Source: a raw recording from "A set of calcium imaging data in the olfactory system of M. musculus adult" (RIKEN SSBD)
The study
In vivo two-photon GCaMP imaging at several levels of the adult mouse olfactory system, comparing activity during nasal airflow and during odors at several dilutions.

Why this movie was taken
It is one trial of a concentration series that includes acetophenone, guaiacol and blank trials. A living, tracheotomized mouse is imaged in the olfactory bulb; GCaMP3 (brighter when calcium rises) is in mitral/tufted cells, inferred to be dendrites in glomeruli. Odor: acetophenone 1:100 (inferred from the file label). Artificial sniffing, one cycle per 0.6 s (inferred). Both panels show the same 505 x 24 µm strip, 0.66 µm per pixel, enlarged 3x. Top: fluorescence in gray, fixed contrast, lightly smoothed. Bottom: dF/F against the mean of 48-53 s, 4 µm blur, detector offset not subtracted: black no change, red +30%, yellow +80%, white +150% or more, blue -25%, cyan -50%. 198 frames, 0.111 s apart, each the mean of 3 scans, cover 48.0-69.8 s of a 73 s recording. Stimulus times are not recorded; onset at about 55 s is inferred from sampled trials of the series, and odor offset is not given. No breathing trace; no motion or bleaching correction, so shifts can mimic dF/F changes.

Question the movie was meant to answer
Does calcium in the mitral/tufted cell strip change around the odor period at this dilution, and if so where, when and in which direction?

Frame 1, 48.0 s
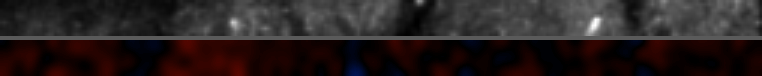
Mitral and tufted cells carry the olfactory bulb's output. Their apical dendrites branch inside glomeruli, where axons of sensory neurons sharing one odorant receptor release glutamate onto them, while periglomerular and granule interneurons restrain them. Depolarization and spiking let calcium in, and GCaMP3 brightens, reporting that activity with a lag. The tracheotomy uncouples nasal airflow from breathing, so artificial sniffs, probably every 0.6 s, set when odor reaches the nose. Airflow itself can also drive sensory neurons mechanically, as other work holds [PMC8007577], so the resting bulb need not be silent. The trial asks whether acetophenone at 1:100 excites or suppresses particular stretches of this strip.

Here the cells are in their pre-odor state, about 7 s before the inferred onset. Fine-textured GCaMP3 fluorescence fits densely packed dendrites, probably belonging to several glomeruli. The dark gaps between them are probably blood vessels or unlabelled tissue, and the few bright spots may be strongly labelled processes or small somata. Calcium sits close to its baseline mean: weak increases cover much of the strip, strongest (about 6%) in the dendrites around the first bright spot, with a small decrease among the dendrites reaching toward the first dark gap. One frame cannot separate sniff-linked activity from noise or tissue movement.

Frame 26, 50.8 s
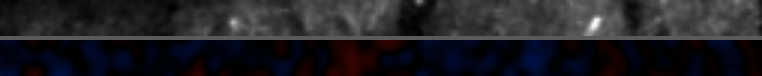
The mitral/tufted dendrites are already following the artificial sniffs, before any odor. Around the first bright spot, calcium rises and falls by about 8-10% either side of baseline, with highs at 48.6, 49.1, 49.7 and 50.3 s. That spacing is the inferred 0.6 s sniff cycle. The dendrites reaching toward the first dark gap ripple with it, about half as strongly and about 0.05 s earlier. The dim stretch and the dendrites between the gaps ripple only by a few percent, and those beyond the second gap barely at all. No stretch settles into lasting excitation or suppression.

Airflow probably drives this by stretching or bending the sensory endings, so that a little glutamate is released with every sniff; trace odor in the air could add to it. A no-odor trial of the same series carries the same ripple, so acetophenone is not needed. The tissue holds its position to well under a micrometre and the ripple differs between neighbouring groups, so movement is a poor explanation. The differing strengths suggest that glomeruli vary in how well their receptor neurons sense airflow. This rhythm is the background that any odor response must exceed or reset.

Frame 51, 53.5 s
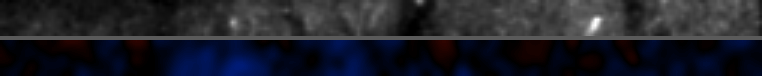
The mitral/tufted dendrites keep cycling with the sniffs and show no trend away from baseline. The group around the first bright spot peaks at 50.9, 51.5, 52.1, 52.7 and 53.3 s, about 7-8% above baseline at most, and dips 7-10% below in between, including at 51.2 and 53.5 s. The dips are therefore the low phase of a regular 0.6 s cycle, not inhibition that builds up.

The dendrites reaching toward the first dark gap rise and fall about 0.05 s ahead of this group, so both probably receive airflow-driven glutamate at nearly the same sniff phase, whether or not they share a glomerulus. Their calcium falls within about 0.2-0.3 s of each high, so GCaMP3 is fast enough here to show single sniffs, although it rounds off the true size of each burst. The weaker ripple between the gaps keeps nearly the same timing, and beyond the second gap it almost disappears into noise.

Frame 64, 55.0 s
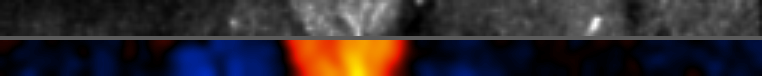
The dendrites between the first bright spot and the first dark gap are now strongly excited, probably by acetophenone arriving with a sniff. Until 54.8 s they only followed the airflow ripple, about 5% either side of baseline. They then jump to about 15% at 54.9 s and about 50% (65% in the strongest processes) at 55.0 s, roughly ten times the pre-odor swing. The same branching processes brighten in place while the bright spots stay put, so tissue movement is a poor explanation.

The active stretch is about 65-80 µm wide with sharp edges, which fits one glomerulus. Sensory axons sharing a receptor probably release a large pulse of glutamate here together, depolarizing the dendritic tufts and letting calcium in. The timing supports the inferred onset near 55 s.

The dendrites around the first bright spot do not join in, so the two groups, nearly in step until now, probably have different receptor inputs. Their calcium should be rebounding from its 54.9 s low, yet it slips a little further, to about 11% below baseline. That could be the start of suppression, but it is still within a point or two of earlier dips.

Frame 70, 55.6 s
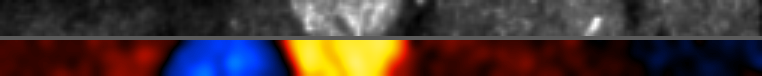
The two neighbouring groups of mitral/tufted dendrites are now driven in opposite directions. In the excited group, calcium peaks at about 65% above baseline at 55.1 s, sags to about 45% by 55.3 s, then climbs to about 85% by 55.6 s. These are two rises one sniff apart, so glutamate probably arrives in pulses, the second adding to calcium not yet cleared.

The dendrites around the first bright spot instead lose calcium smoothly, from about 11% to 24% below baseline, without the rebound that every earlier sniff brought. The bright spot dims in place. The slide is steep at first and flattens by 55.5 s, as clearance would look if sniff-driven calcium entry had stopped. The affected stretch, roughly 50-75 µm wide, has a sharp border, so it probably belongs to a separate glomerulus. This now exceeds the pre-odor dips, so these dendrites are suppressed. Their sensory axons may be releasing less glutamate, which accompanied nearly all such calcium suppression in other work [PMC8059884], or interneurons may be inhibiting them; GCaMP3 cannot distinguish these.

In the last frame the dimly labelled dendrites on the far side, and those between the gaps, both rise to about 8-10% above baseline, perhaps weaker responses to the second sniff.

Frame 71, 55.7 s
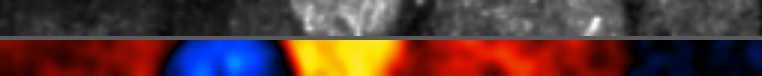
The mitral/tufted dendrites between the first and second dark gaps now clearly join the excitation. In one frame, about 0.11 s, their GCaMP3 signal rises from about 8% to nearly 25% above baseline, and to about 35% in the most active processes. The dendrites brighten in place, and those beyond the second gap stay slightly below baseline, so neither sideways drift nor a brightness change across the whole strip explains the rise.

The active stretch spans about 110-130 µm, so it may include more than one glomerulus. It follows the first excited group by roughly 0.8 s, perhaps because its sensory axons respond more weakly to acetophenone and needed a second sniff, or because inhibition delayed its output. The dimly labelled dendrites beyond the suppressed group also hold a small rise, about 13%, so they too are probably starting to respond.

The first group has passed this sniff's peak and slips from about 85% to 75%, while the newly joined dendrites are still climbing, a first hint that glomeruli peak at different times after a sniff. The suppressed dendrites stay about 25% below baseline.

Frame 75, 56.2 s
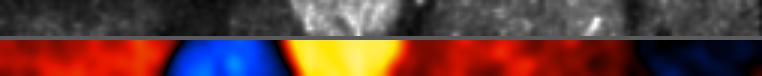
The most strongly excited mitral/tufted dendrites receive another sniff's worth of drive. Their calcium slips to roughly 55-60% above baseline at 55.9-56.0 s, then climbs to about 90% by 56.2 s. This is their third rise, spaced like the pre-odor sniff cycle, so glutamate is probably still delivered sniff by sniff.

The dimly labelled dendrites on the other side of the suppressed group hold a small response, about 10% above baseline, then jump to about 27% within the last frame. A second, larger step one sniff after the first fits a glomerulus whose drive builds over several sniffs, though one frame at low resting fluorescence must still be seen to last.

The dendrites between the dark gaps peak at about 30% at 55.9 s, just when the strongest group is at its low, and fall to about 20% as that group recovers. Their recruitment was more than a one-frame flicker, and they appear to respond later in the sniff, through slower input or delayed output. The suppressed dendrites stay about 25% below baseline and have lost nearly all of their sniff ripple, suggesting sustained reduction in drive rather than a brief dip after each sniff.

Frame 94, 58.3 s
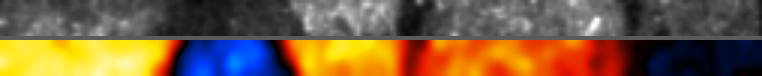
The dimly labelled mitral/tufted dendrites beyond the suppressed group are now strongly recruited, one sniff at a time. Their calcium peaks at about 55% above baseline at 56.4 s, 85% at 57.0 s, 97% at 57.5 s and 105% at 58.2 s, falling 15-25 points between. Fine processes brighten in place. Each sniff probably adds glutamate before earlier calcium clears; slowly building odor in the nose or fading inhibition could contribute. In trials of the same series at 1:300 and 1:2700 this group responds far less or hardly at all, which fits receptors with low sensitivity to acetophenone.

The first excited group cycles between about 65-70% and 100%, peaking at about 105% at 57.4 s. The dendrites between the gaps cycle between about 25% and 45-50%, nearly opposite to it. The order within each sniff is the same every time: the first group peaks, the dim group about 0.17 s later and the between-gap group about 0.25 s later. Before odor all three moved within about 0.1 s, so acetophenone has spread their timing, probably through differing receptor-neuron latency or local circuits. Inhalation-linked latencies of these cells also vary widely in other work [PMC6597857].

The suppressed dendrites stay about 23% below baseline with hardly any ripple. Those beyond the second gap remain only slightly below baseline.

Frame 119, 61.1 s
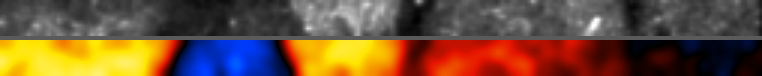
All three excited groups keep following the sniffs, but two of them slowly weaken. Between the dark gaps, successive highs shrink from about 44% above baseline at 58.3 s to 42, 36, 32 and about 30% by 60.6-61.1 s, and the lows from about 25% to 15-18%. The first excited group loses about the same fraction: highs from about 92% to 78%, lows from about 67% to 55%. Because highs and lows fall together, this is a true decline rather than a different sniff phase. Their sensory axons may be adapting, or interneurons may be restraining them more.

The late-recruited dendrites stop climbing but do not settle. They peak at about 100-108% with every sniff from 58.7 to 60.5 s and fall to about 70-80% between, so each sniff's calcium entry is matched by clearance before the next. Their latest peak, at 61.1 s, reaches only about 80%, an early sign that drive may be falling.

The suppressed dendrites remain about 20-23% below baseline and still barely ripple; with calcium this low, GCaMP3 may have little further to fall. Those beyond the second gap hover near baseline, with a few faint rises of 2-3%.

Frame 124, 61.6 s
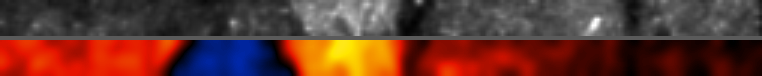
The late-recruited mitral/tufted dendrites are rapidly losing their excitatory drive. Their calcium falls from about 80% above baseline at 61.1 s to about 30% at 61.6 s, far below the 70-80% at which earlier sniffs caught it and lifted it again. A drop this fast suggests that calcium entry has nearly stopped and clearance dominates. Odor removal is now plausible, though the offset time is unknown; adaptation or growing inhibition could also contribute.

The suppressed dendrites hold about 20% below baseline until 61.5 s, then recover to about 12% below in one frame. The bright spot brightens in place. This comes when the pre-odor airflow rhythm would predict a rise, so sniff-driven calcium entry may be returning, but it must repeat. Those beyond the second gap edge to about 6% above baseline on the same frame.

The first excited group dips to about 56% at 61.2 s, rises to about 70% at 61.4 s and is slipping again by 61.6 s. That high follows the previous one by only about 0.45-0.55 s, so its timing within the sniff is moving earlier. Its sensory axons may be more sensitive to acetophenone and still respond to residual odor. The dendrites between the gaps rise to about 30%, then fall to about 16%, except for a small patch beside the first gap that stays near 35-50%.

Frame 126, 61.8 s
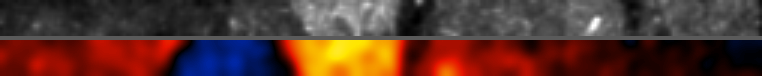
The late-recruited mitral/tufted dendrites keep clearing calcium with little sign of new entry. Their GCaMP3 signal falls from about 30% to 18% above baseline, with the stretch bordering the suppressed group lagging slightly. The decline has now run about 0.7 s without a rebound, longer than one sniff cycle, and it slows as the signal gets smaller, as clearance predicts once glutamate drive has largely stopped. That makes odor removal more plausible, but adaptation or inhibition could do the same.

The suppressed dendrites reach a small high at 61.7 s, about 8% below baseline, and begin to slip again. That moment is within a few hundredths of a second of where their pre-odor rhythm would place a peak, so the airflow-driven pulse is probably re-emerging beneath a remaining suppression.

The first excited group stays near 62-67%, turning upward, so odor may still be reaching its sensitive sensory axons. The dendrites between the gaps remain near 15%, missing the rise a further sniff should have brought, except for a small patch beside the first gap at about 40%, perhaps a few processes with their own drive. Those beyond the second gap return to baseline.

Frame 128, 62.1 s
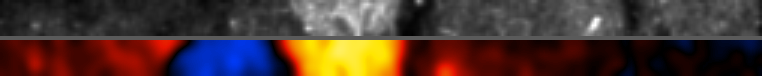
The suppressed mitral/tufted dendrites pass from the high to the low of a sniff cycle. Their GCaMP3 signal falls from about 11% to 18% below baseline by 62.1 s, across the whole group and within its earlier borders. Since they had hardly rippled during the odor response, one clear rise and fall on the pre-odor beat suggests that airflow is again letting calcium in, on top of a suppression that has not yet lifted. Renewed inhibition alone would look similar over a single cycle.

The first excited group moves the other way, from about 67% to 80%. Glutamate is therefore probably still arriving there, at a different sniff phase from its neighbour, which makes complete odor clearance from the nose unlikely. Before the odor these two groups rose together.

The late-recruited dendrites slip only slightly further, to about 14%, still without a rebound. Those between the gaps fall to roughly 10%, while the small patch beside the first gap stays higher, near 30%. Those beyond the second gap hover around baseline.

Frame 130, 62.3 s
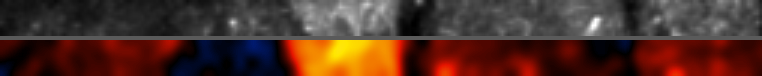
The suppressed mitral/tufted dendrites rise with another sniff, this time almost to baseline. Their calcium climbs over two successive frames, from about 18% below baseline to 10% and then 3% below, and the bright spot brightens in place. The rise comes about 0.6 s after the one at 61.6 s and goes further, so airflow-driven entry has returned while suppression weakens.

The dendrites beyond the second gap, nearly silent before and during the odor response, rise together to about 14% above baseline, clearly more than their own pre-odor ripple of 1-2%. Airflow-driven glutamate, or release from inhibition, could lift them, but two frames are brief evidence. Those between the gaps stay near 10% on average, with only small patches higher.

The first excited group meanwhile falls from about 80% to 60%, and the late-recruited dendrites drift lower, to about 8%. These opposite changes, with the tissue otherwise in place, argue against movement or a strip-wide brightness change. The first group's fall is within its usual cycle, so it still receives drive.

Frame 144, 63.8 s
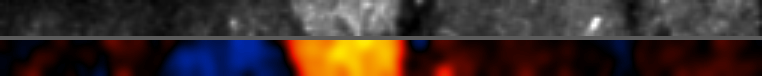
The mitral/tufted dendrites that odor had suppressed have regained their airflow rhythm. Their calcium peaks near or slightly above baseline at 62.4, 62.9 and 63.5 s and falls to about 11% below at 62.6, 63.3 and 63.8 s. The swing is about as large as before the odor, and its highs fall where the pre-odor beat predicts, so the sniff-driven input is probably intact. The whole cycle sits only about 4% too low, so little suppression is left.

The first excited group now cycles in opposition, highest when its neighbour is lowest, about 0.3 s apart, although before the odor the two rose together. The dendrites between the gaps and beyond the second gap stay close to the neighbour's timing, the latter rising to about 13% with each sniff. A shared depth shift would not reverse one group alone. The first group's remaining drive may therefore arrive at another sniff phase, perhaps from odor released late out of the nasal lining, or through inhibition timed by its neighbours. Its highs slip from about 75-80% to 64%, suggesting slowly fading input, although it clearly outlasts the late-recruited group, now back near baseline. The small patch beside the first gap stays partly raised, near 20-25%.

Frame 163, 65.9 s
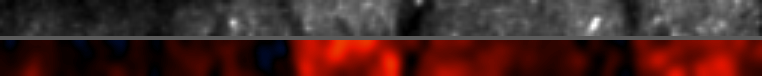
The first excited mitral/tufted dendrites are losing their odor drive one cycle at a time, while those beyond the second gap become more active than before the odor. In the first group, successive highs shrink from about 64% above baseline at 63.8 s to 58, 51 and 46% at 65.6 s, and successive lows from about 40% at 64.1 s to 24% at 65.9 s. Such a slow, rippling decline fits waning glutamate release, from residual odor clearing or adapting axons, more than simple calcium clearance. Prolonged glutamate signals that return slowly after odor offset are known from other work [PMC8059884].

The dendrites beyond the second gap peak at about 23% at 64.2 s and then at 15-18% with each sniff, at 64.6, 65.3 and 65.9 s, falling to about 8-10% between. Both the mean level and the ripple are larger than before the odor, so this is a repeated response, probably airflow-driven input with inhibition lifted, or a rebound.

The formerly suppressed dendrites cycle from about 5% above baseline to 6-10% below. Their dips match the ordinary pre-odor lows and only their highs are slightly smaller, so suppression is almost gone. The small patch beside the first gap shrinks but stays above its neighbours.

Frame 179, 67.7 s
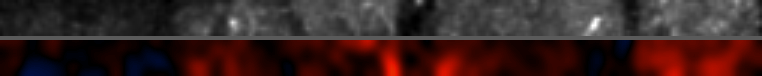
The first excited mitral/tufted dendrites have nearly lost their odor-driven excitation but still follow each sniff. Their calcium highs shrink from about 39% above baseline at 66.2 s to 32% at 66.8 s and 26% at 67.4 s, and the lows from about 17% to 8%. Because highs and lows fall together, the sustained component is fading while the ripple persists, as if residual glutamate drive wanes beneath a sniff-timed input. A narrow edge beside the first gap ripples with them but stays higher, about 25-35%, perhaps a few more strongly driven processes.

The formerly suppressed dendrites now swing evenly through baseline, from about 8% below to 8% above, just as they did before the odor. Their suppression has therefore lifted, and the dips are the normal low phase of the airflow cycle. The first group still runs in opposition to them.

The dendrites beyond the second gap remain elevated, cycling between about 7% and 17%, so their late activity persists. The late-recruited group stays near baseline, and those between the gaps ripple gently just above it.

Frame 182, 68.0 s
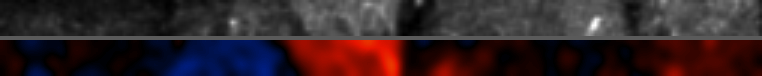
The two neighbouring mitral/tufted groups pass through another opposed swing, so sniff-timed activity is outlasting most of the odor response. In the first excited group, calcium climbs from about 8% above baseline at 67.7 s to 18% at 67.9 s and 21% at 68.0 s, with the edge beside the first gap near 30%. This high comes about 0.65 s after the one at 67.4 s and is lower than it, so the sustained drive is still fading even though each sniff continues to lift calcium here, through airflow or residual odor.

The formerly suppressed dendrites fall from about 8% above baseline to 8% below, the full size of their ordinary airflow swing. Their decline starts by 67.8 s, before most of the first group's rise, so calcium clearance after their own sniff phase is enough to explain it and no added inhibition is required. The dendrites beyond the second gap also ebb, from about 15% to 8%, within their usual cycle.

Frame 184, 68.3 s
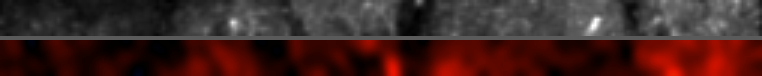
The mitral/tufted groups complete the other half of the opposed cycle, so sniff-timed activity continues with little odor drive left. In the first excited group, calcium falls from about 21% above baseline to 14% by 68.1 s and 8% by 68.3 s. The formerly suppressed dendrites climb from about 8% below baseline to 10% above, about 0.6 s after their last high. Those beyond the second gap return to about 18%, and those between the gaps rise to about 9%. These three groups probably share a sniff phase of airflow-driven glutamate release, as they nearly did before the odor; the first group is the one out of step.

The first group's drop, about 13 points in 0.22 s, is only a little faster than its pre-odor ripple and slower than its falls during strong excitation, so clearance after each pulse can account for it. The edge beside the first gap also falls, from about 30% to about 20%, so its extra drive is beginning to fade with the rest.

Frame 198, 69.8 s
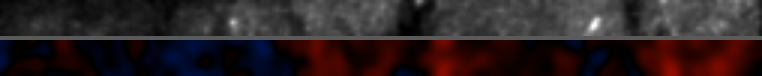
The first excited mitral/tufted dendrites lose the last of their sustained odor response, leaving mainly a small sniff-timed ripple. Their calcium reaches about 14% above baseline at 68.6 s and only 6-7% at 69.3 and 69.8 s, and slips slightly below baseline in between. The edge beside the first gap falls to near baseline by 68.8 s. Even with the odor response gone, this ripple still opposes its neighbour's, so the group has not returned to its pre-odor timing.

The formerly suppressed dendrites swing from about 10% above baseline to 6% below, as strongly as before the odor and on the same beat, so no suppression remains. Those beyond the second gap repeatedly return to 17-19% and never fall back to baseline, so their late activity outlasts the odor response, probably through airflow input, altered inhibition or rebound. Those between the gaps reach about 10% with each sniff.

Overall, this trial shows glomerulus-sized excitation, delayed recruitment and neighbouring suppression beginning near 55 s, consistent with acetophenone at 1:100, set on an airflow rhythm that runs throughout. Stimulus times are not recorded, so odor and airflow contributions cannot be fully separated.

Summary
Mitral and tufted cell dendrites receive glutamate from odorant-receptor-specific sensory axons in glomeruli, while interneurons restrain them; GCaMP3 reports the resulting calcium with a lag. From 48.0 to 54.8 s, calcium already rippled with the artificial sniffs every 0.60 s, by about 8% around the first bright spot and 5% in the dendrites between it and the first dark gap, nearly in step. At 54.9 s the latter were strongly excited, reaching about 85% above baseline by 55.6 s and 105% at 57.4 s. The group around the bright spot fell to about 24% below baseline and lost its ripple, through reduced input or inhibition. Dendrites between the gaps joined at 55.6-55.9 s. The dim, late-recruited group rose slightly at the same time, climbed stepwise from 56.2 s to peaks of 100-108%, then collapsed from 61.1 s. The suppressed group regained its rhythm from 61.6 s, on the pre-odor beat, and was almost back to baseline by about 63 s. The first group's excitation faded slowly until about 69 s. Dendrites beyond the second gap became active from 62.2 s and stayed at 15-20% above baseline at their highs.

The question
Yes, calcium changes around the inferred odor period, in both directions and in different places. The movie answers where, when and in which direction clearly, but attributes the changes to acetophenone 1:100 only partly. The frames at 55.0-55.7 s show excitation between the first bright spot and first gap, suppression beside it, and weaker excitation between the gaps; 58.3 s shows late recruitment. The 61.6 s frame shows the pattern loosening, and 65.9 and 69.8 s show recovery. These changes far exceed the sniff ripple before 54.8 s, and the tissue shifts by less than 0.3 µm on average, so movement is a poor explanation. A no-odor trial of the series keeps the ripple throughout, with only a dip of about 5-6% at 55-61 s around the first bright spot and between the gaps, so a small part of the change there may come from switching the air. Trials at 1:300 and 1:2700 show the same excitation and suppression of the two neighbouring groups, while late recruitment shrinks to about a quarter and then nearly vanishes. Stimulus times are missing, and the unsubtracted detector offset makes percentages hard to compare between groups.

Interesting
1. The suppressed dendrites lost their ripple from about 55.5 to 61.5 s, then resumed it on the pre-odor beat and at nearly its former size. Suppression was about equally deep across a 27-fold dilution range, so it may reach a floor where airflow-driven calcium entry is silenced. Interneurons or weaker axonal release could do this; other work found reduced glutamate with nearly all such suppression [PMC8059884]. I am confident of the pattern, not the mechanism. Imaging glutamate here, and blocking GABA receptors, would separate these.

2. Odor changed the timing within the sniff. Before it, the groups rippled within about 0.1 s of each other; during it, the late-recruited and between-gap groups peaked about 0.17 and 0.25 s after the first group; afterwards the first group ran in opposition to the formerly suppressed one to the end. The no-odor trial shows no such reversal, and 1:300 repeats it. Lingering odor reaching sensory neurons late in the sniff, or phase-locked inhibition, could explain it. Confidence in the shift is high, in its cause low. A recorded sniff trigger, faster scanning and altered sniff rates would test it.

3. Dendrites beyond the second gap, near baseline during the main response, were active from about 62.2 s to the end. The same late activity follows 1:300, is weak after 1:2700 and is small or absent without odor, so drift is unlikely; rebound after inhibition or a response to odor removal is more likely. Confidence is moderate. Repeated trials with varied odor durations, plus inhibition blockade, would distinguish them.

